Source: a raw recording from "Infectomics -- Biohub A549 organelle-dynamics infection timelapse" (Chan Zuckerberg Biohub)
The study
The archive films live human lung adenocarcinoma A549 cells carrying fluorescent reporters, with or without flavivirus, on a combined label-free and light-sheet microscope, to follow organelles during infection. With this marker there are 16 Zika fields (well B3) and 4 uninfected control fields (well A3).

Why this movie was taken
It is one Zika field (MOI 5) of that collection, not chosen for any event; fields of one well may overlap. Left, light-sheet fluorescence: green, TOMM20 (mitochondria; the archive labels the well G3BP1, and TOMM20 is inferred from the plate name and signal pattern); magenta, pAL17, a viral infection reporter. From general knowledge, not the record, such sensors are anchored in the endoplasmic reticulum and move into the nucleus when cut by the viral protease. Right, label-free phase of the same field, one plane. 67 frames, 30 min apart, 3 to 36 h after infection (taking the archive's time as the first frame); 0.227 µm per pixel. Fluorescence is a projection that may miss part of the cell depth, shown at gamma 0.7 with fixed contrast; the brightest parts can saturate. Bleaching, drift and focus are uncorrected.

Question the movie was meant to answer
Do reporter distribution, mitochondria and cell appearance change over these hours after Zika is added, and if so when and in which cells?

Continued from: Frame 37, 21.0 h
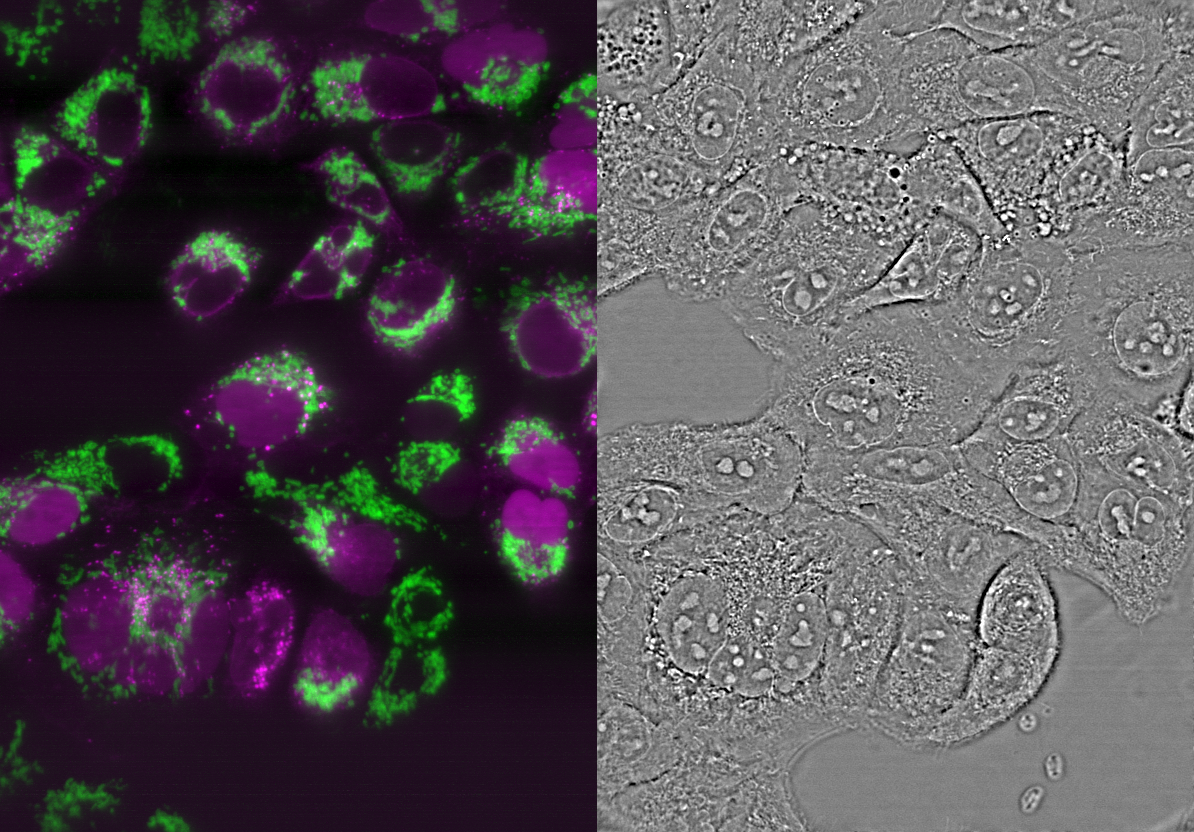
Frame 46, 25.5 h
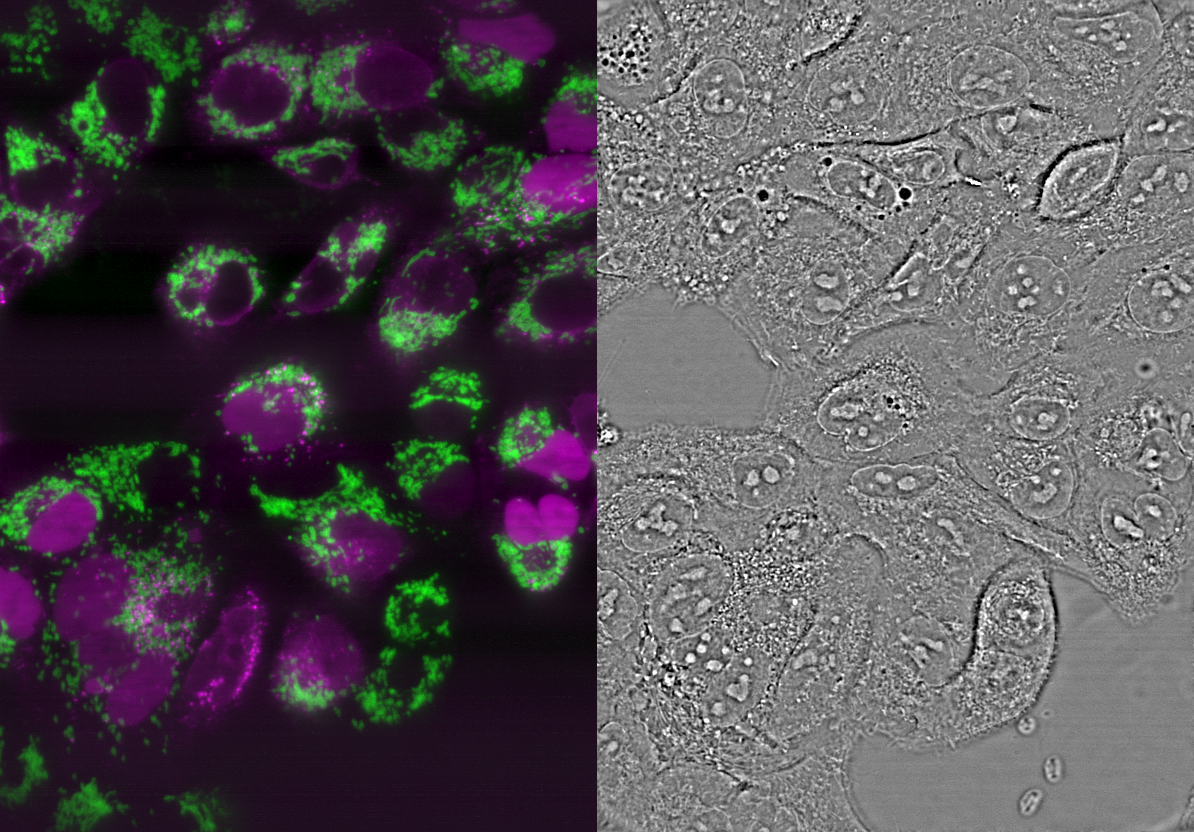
Probable viral protease activity stays strongest in the right-edge cluster, where the lower nucleus brightens about a tenth more, and the left-edge sisters' nuclei gain about a fifth. The lower right-edge nucleus is deeply notched by 25.5 h over the mitochondria-ringed pocket beneath it. In other human cell lines Zika assembles a ring-shaped, ER-derived replication compartment beside the nucleus, around the centrosome and with Golgi on it (PMC13517270). That may be forming here, although an ordinary Golgi or centrosome region could look similar.

Elsewhere the evidence is weaker. The central cell's nucleus holds level and perinuclear puncta remain, while its right-edge neighbour's nucleus dims after 22.5 h. The narrow cell beside the multinucleate-looking one elongates and keeps pAL17 puncta along its edge.

Mitochondria become shorter in several cells: in the multinucleate-looking cell they are now separate short rods and grains. Zika fragments mitochondria in neural cells within 24 h (PMC7785723), but they also shorten, apparently less, in uninfected A549 fields, so the cause is open.

A cell with little reporter near the top right repeatedly contracts and relaxes with mitochondria still around its nucleus, which favours cytoskeletal tension over mitosis or death. Beaded cells beside it smooth out. No division or death is evident.

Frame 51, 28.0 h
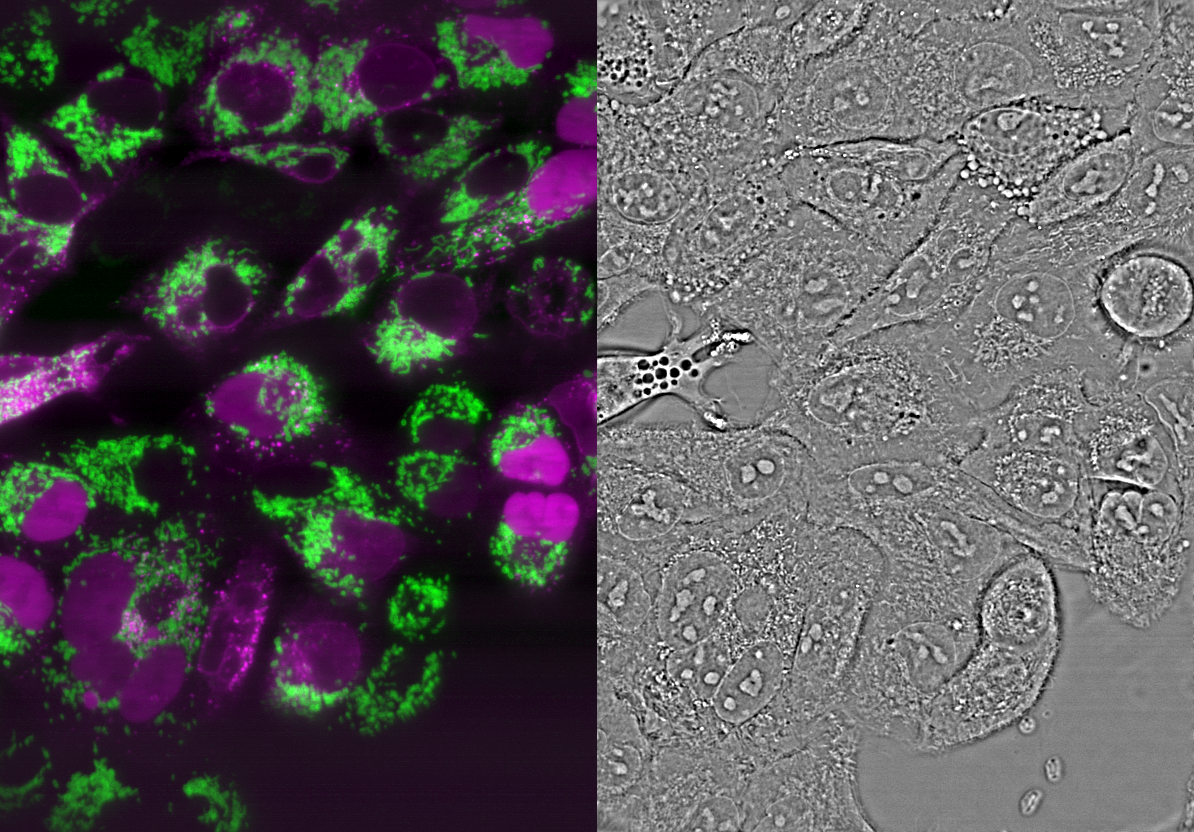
Organelles are being rearranged beside several nuclei, while cell division may still continue. In the large central cell, mitochondria encircle a pocket that presses into the evenly pAL17-filled nucleus by 27.5 h, and reporter puncta scatter toward the periphery. The older pocket between the nuclei of the multinucleate-looking cell, present since about 15.5 to 17 h, now looks clearer of reporter. These could be the ER-derived replication compartments described in other Zika-infected cells, but a Golgi or centrosome region remains possible. The right-edge cluster's nuclei brighten again by 28 h, though the lower nucleus loses some of its notch, so that shape is not fixed. A narrow seam begins to open between the cluster's two cells.

From 26 h a cell crawls into the gap from the left edge, carrying large, low-index, probably fluid-filled vacuoles. Zika can induce ER-derived vacuoles in other cells, but an uninfected A549 cell in a parallel field carries similar dark vacuoles around its nucleus for many hours, so they need no virus. Its pAL17 is cytoplasmic, and its nucleus is not identifiable.

The right-edge neighbour rounds abruptly at 28 h, its nuclear outline lost and mitochondria dispersed, probably entering mitosis. The contractile top-right cell beads and recovers, then beads again.

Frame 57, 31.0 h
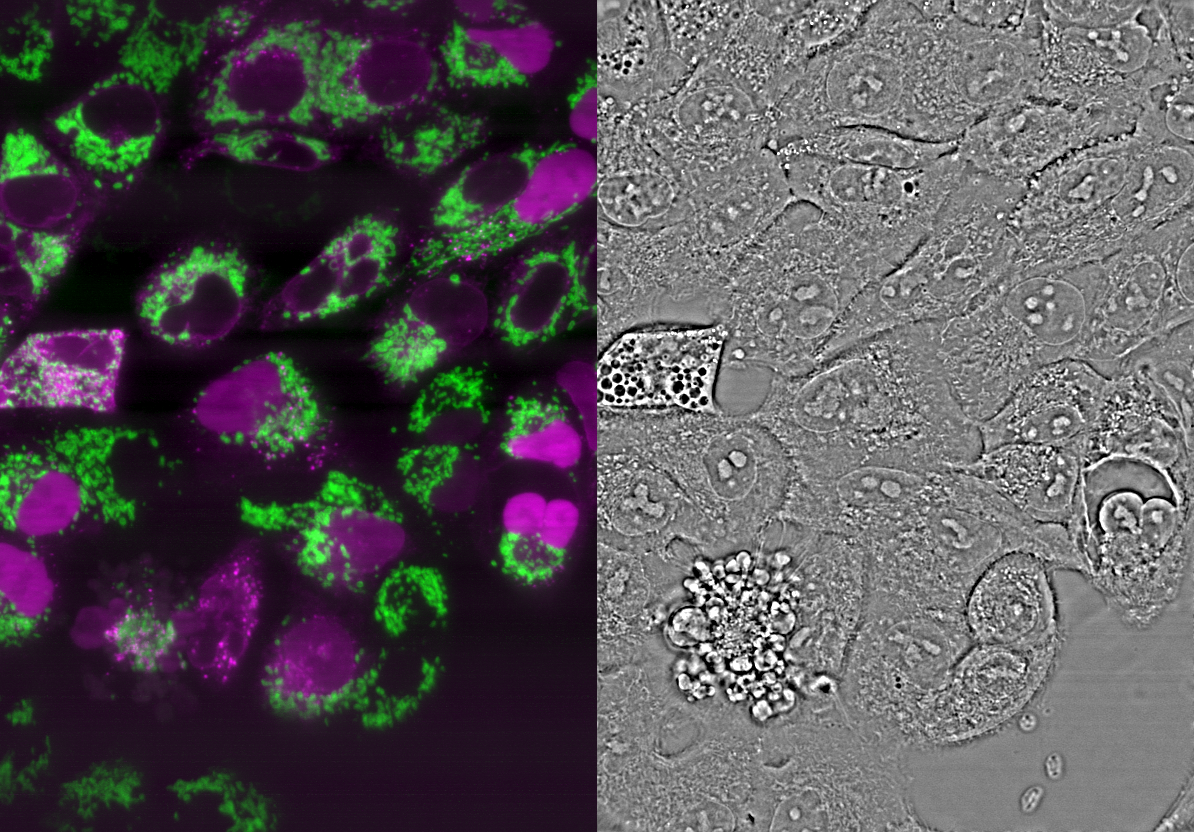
The multinucleate-looking cell dies, the first clear death in this field. It is still spread at 30 h, but by 30.5 h it blebs all over and its mitochondria draw in around the pocket. By 31 h it is a shrunken cluster of blebs, its large, only modestly pAL17-filled nuclei reduced to faint patches. That speed and form suggest apoptosis, in which caspases drive actomyosin blebbing and nuclear breakdown. Zika could trigger it, but so could the strain of several nuclei; its mitochondria had already broken into short pieces hours before.

The right-edge neighbour was in mitosis: it bulges and pinches at 28.5 h, and by 29 h two daughters lie side by side, each with mitochondria ringing a nucleus low in pAL17. In the adjacent strongly pAL17-positive cluster, the seam between the two cells widens by 28.5 to 29 h into a smooth cavity against the two-lobed nucleus. Its start along the cell border favours a gap between cells over a vacuole.

The vacuolated cell now reveals a nucleus dimmer than its reporter-rich cytoplasm, so its vacuolation comes without evident cleavage. The central cell's mitochondria-ringed pocket closes from 29.5 h, weakening the replication-compartment reading there.

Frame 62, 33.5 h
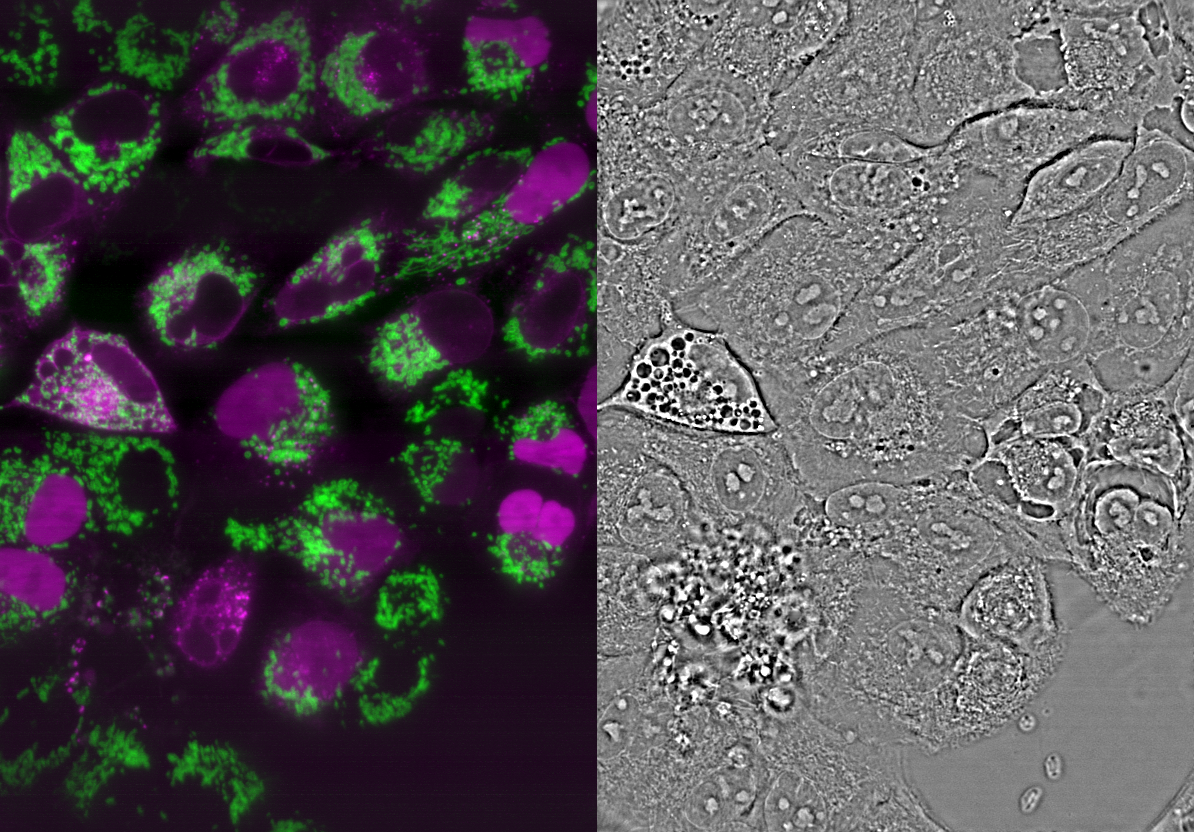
The dead multinucleate-looking cell disintegrates: its blebs break into loose fragments by 32 h, and TOMM20 and pAL17 dwindle to scattered specks by 33.5 h. This looks like late apoptosis passing into membrane failure, since no neighbour is clearly seen engulfing it. Nearby strongly pAL17-positive cells survive, so probable protease activity does not mean imminent death.

The vacuolated cell keeps crawling into the gap and spreads into a triangle. Its pAL17 and mitochondria now visibly surround round voids, with reporter concentrated beside a dimmer nucleus. ER-derived vacuoles would look like this, as would cytoplasm squeezed between any vacuoles. In the pAL17-punctate cell beside the debris, reporter outlines rounded dark compartments, probably lobes of a folded nucleus edged by reporter in its envelope; similar internal lines were there before, so this need not be vacuolation.

Near the right-edge cluster, neighbours contract and smooth spaces open around them by 33 h, again favouring an intercellular gap for the earlier cavity. Strong nuclear pAL17 persists there and at the left edge, and the lower of the two daughters near the debris slowly gains an even nuclear fill. Mitochondria elsewhere remain spread, mostly as short rods.

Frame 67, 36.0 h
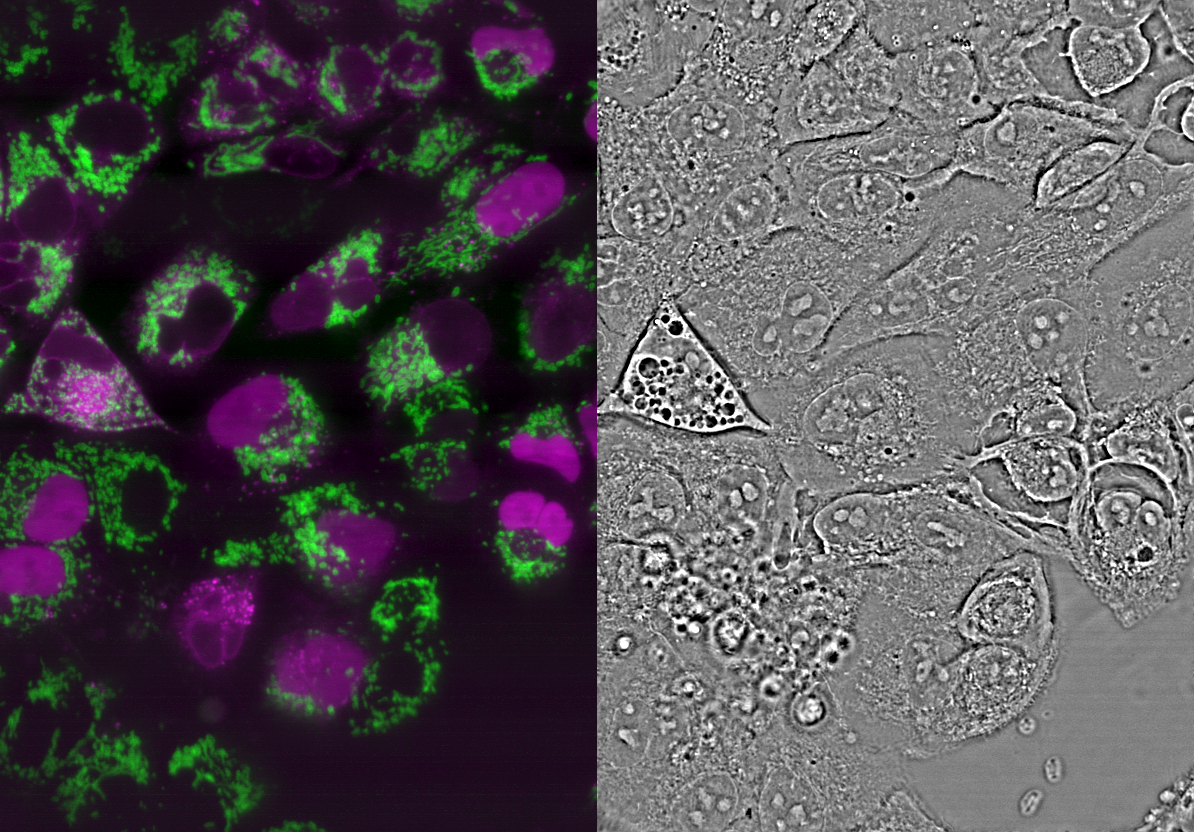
Cells can still divide 36 h after Zika exposure. Two neighbours at the top edge, spread at 33.5 h with pAL17 puncta around their nuclei, round up together by 34 h. They lose their nuclear outlines as mitochondria and reporter disperse by 34.5 h, and become two pairs by 35 h. The daughters flatten by 36 h with only dim nuclear pAL17, again showing that mitosis alone need not fill nuclei with reporter. Such synchrony suggests sister cells, but their lineage is unproven.

Strong nuclear pAL17 persists in the right-edge cluster, at the left edge and at the top right. The lower daughter beside the debris joins weakly: its nucleus has risen about 1.7-fold since 28 h while other nuclei level off or decline slightly. Probable protease activity is therefore still reaching new cells, though only some. In the top-right positive cell, the nucleus curves around a mitochondria-ringed pocket as the cell contracts; a replication compartment or Golgi could explain it.

The vacuolated cell survives with its voids. In the punctate cell, puncta gather at one side while reporter still outlines the rounded compartments, so progressive vacuolation is unsupported. The dead cell's debris scatters further, while neighbouring mitochondria persist.

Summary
Zika virus translates its polyprotein at the ER, and the viral protease should free pAL17 to enter nuclei, while TOMM20 follows the mitochondria. For the first 12 h cells mainly divided. Mitochondria fragmented in dividing cells and re-formed threads within about an hour in the spindle-shaped cell's daughters. From about 13.5 h a right-edge cluster gained even nuclear pAL17; its lower nucleus roughly doubled by 20 h and was nearly threefold by 30 h. The left-edge sisters brightened together from about 18 h, and the dumbbell cell's daughters near the top right rose gradually after their birth at about 12.5 h. The central cell changed less: its nucleus gained about a third by 20 h, only regaining its starting level. A daughter near the debris brightened slowly after 28 h. This fits protease cleavage in a subset of cells at different times. Mitochondria shortened in several cells. A multinucleate-looking cell blebbed at 30.5 h, probably apoptotic, and disintegrated by 33.5 h. A vacuolated cell entered from 26 h and survived. Cells with low nuclear pAL17 still divided at 28.5 and 34 to 35 h.

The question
Reporter distribution does change, in a subset of cells and from about 13.5 h. Two fields of one uninfected well show no such filling: their nuclei dim over the same hours, while a second Zika field fills many nuclei, mostly after about 21 h. The nuclear rise therefore goes with Zika, although one well of each cannot exclude a well effect and viral staining is absent. In dengue infection a similar reporter enters nuclei from about 8 h (PMC9640912). Loss of reporter around the mitochondria is not a viral sign by itself, since it roughly halves in uninfected cells too. Many cells express too little pAL17 to be classed. Mitochondria go from threads to short rods in several cells, as reported for Zika in neural cells (PMC7785723), but uninfected fields also shorten somewhat, so a viral share is unproven. Beading, contraction, division and a vacuolated cell all occur without virus, and the single death is not clearly linked to cleavage.

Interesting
First, nuclear pAL17 rises in sister cells: the left-edge pair born by 8 h, the right-edge cluster where a division finished at about 8.5 h, and the dumbbell pair born at about 12.5 h. The left-edge sisters rise almost in step, ten hours after birth. Daughters may inherit viral RNA and replication sites, or simply similar reporter levels. Confidence is moderate; full lineage tracking with viral RNA imaging would test this.

Second, some positive cells have lobed or indented nuclei with mitochondria-ringed pockets beside them (top right from about 18 h, right edge from about 19.5 h, centre at 27.5 h). In other human cell lines Zika builds a ring-shaped replication compartment beside the nucleus, around the centrosome and with Golgi on it (PMC13517270). The pockets fit that, but the right-edge nucleus was lobed before it filled, the central pocket was transient, and an ordinary Golgi region could look alike. Confidence is low; staining for double-stranded RNA, NS3, Golgi and centrosomes, or correlative electron microscopy, would decide.

Third, the vacuolated cell crawls and survives while its reporter stays mainly cytoplasmic. A similar cell in an uninfected field makes a stress or lipid-like origin as plausible as infection with poor cleavage. An ER-lumen marker, a lipid dye, NS3 staining and counts across control fields would distinguish these.

